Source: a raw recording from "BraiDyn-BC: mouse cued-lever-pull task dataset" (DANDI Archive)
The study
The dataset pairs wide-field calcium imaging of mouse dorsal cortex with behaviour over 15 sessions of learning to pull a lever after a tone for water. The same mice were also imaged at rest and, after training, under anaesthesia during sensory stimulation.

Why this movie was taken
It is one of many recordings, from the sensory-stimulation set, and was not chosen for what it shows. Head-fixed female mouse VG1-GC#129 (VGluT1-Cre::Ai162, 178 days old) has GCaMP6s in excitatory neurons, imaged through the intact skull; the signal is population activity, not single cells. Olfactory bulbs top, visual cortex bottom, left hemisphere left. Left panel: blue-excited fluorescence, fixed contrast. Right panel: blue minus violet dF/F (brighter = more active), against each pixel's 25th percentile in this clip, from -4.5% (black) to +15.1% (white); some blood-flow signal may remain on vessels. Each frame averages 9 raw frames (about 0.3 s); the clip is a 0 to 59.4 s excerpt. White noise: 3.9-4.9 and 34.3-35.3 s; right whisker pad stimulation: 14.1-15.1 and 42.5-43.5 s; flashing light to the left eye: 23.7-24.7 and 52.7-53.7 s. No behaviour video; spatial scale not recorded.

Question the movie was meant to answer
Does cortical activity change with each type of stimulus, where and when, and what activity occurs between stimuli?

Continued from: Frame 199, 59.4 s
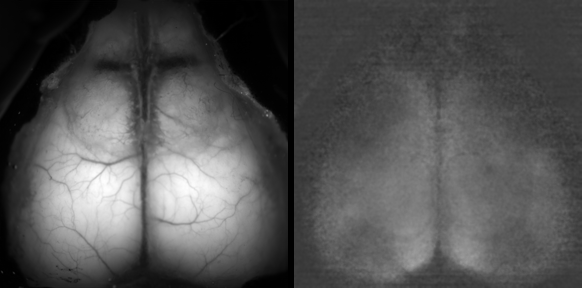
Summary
GCaMP6s reports pooled excitatory activity across an anaesthetised dorsal cortex that alternates between widespread active and quiet states, probably Up and Down states of slow oscillation. Waves recurred every few seconds, often recruiting both hemispheres within about 0.6 s, consistent with recurrent excitation coordinated by callosal and thalamic links. Routes varied. Some waves began posteromedially (12.6, 46.2, 52.2, 59.1 s), others along the midline (7.5, 31.8 s) or in parietal cortex (40.2, 48.0 s). Some stayed regional, as when visual and retrosplenial cortex re-ignited alone at 19.5–19.8 s. Retrosplenial cortex often fell quiet first (8.7, 35.7, 43.8, 48.9 s), but not at 33.0 s or at 57.3–57.9 s, when activity ended from back to front. Silence between waves was sometimes profound (28.8, 39.0–39.9, 51.9 s), probably from adaptation, synaptic fatigue or inhibition. Stimuli fell on this changing background: noise on quiet cortex, the first whisker trial and second flash on ongoing waves. After the second flash, right visual cortex stayed active to 55.8 s while its surroundings fell silent.

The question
Largely yes, with two trials each. Between stimuli, activity consists of spontaneous, mostly bilateral waves (8.4, 11.1, 13.8, 41.1, 48.9 s). Each stimulus was followed within about 0.6 s by a change in the expected area, soon merged into wider activity. Noise: both posterolateral edges, near auditory cortex, plus right parietal cortex (4.2, 34.5 s). Right whiskers: left lateral somatosensory cortex rose while the right did not (14.4 s) or rose less (42.9 s). Left-eye light: right visual cortex rose first (24.0, 52.8–53.1 s), then both sides, with bilateral peaks near or after light-off (25.5–26.1, 54.3 s). Each second trial's first change resembled the first trial's more than any other moment. Another anaesthetised mouse of the dataset shows the same starting sites, with a clearly one-sided visual response and one clearly one-sided whisker response. Late features are less reliable: bright edges (8.1, 9.9 s), a left somatosensory bias (57.0–57.6 s) and a right visual bias (49.5–50.4 s) also occurred without the matching stimulus. Similar starts can be spontaneous, so single-trial coincidence is not excluded. In other mice, sensory stimuli in the slow-wave state evoke large waves starting in the matching cortex (PMC9722264).

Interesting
1. Retrosplenial cortex often leaves the active state early. Its neurons may adapt faster or receive stronger inhibition. I am fairly confident of the pattern, though midline blood signal could exaggerate it, and unsure of the cause. Silicon-probe recordings in retrosplenial and parietal cortex, with local inhibition manipulated, would test it.

2. Posteromedial visual and retrosplenial cortex repeatedly starts waves, suggesting a favoured ignition site; coactivation of posterior medial cortex also dominates deep isoflurane anaesthesia in other mice (PMC11116703). Confidence is moderate, as other routes occur and thalamus is unseen. Mapping onsets over long recordings, then silencing this site or its thalamic inputs optogenetically, would show whether it drives waves.

3. The right olfactory bulb signal is only loosely coupled to cortex: visible in quiet cortex at 50.4 s, yet faint during the strong wave at 35.4 s. Mitral or tufted cells may follow breathing or odour input instead, but uncorrected blood flow is plausible. Confidence is low. Recording respiration, controlling odours and imaging a GFP control would help.

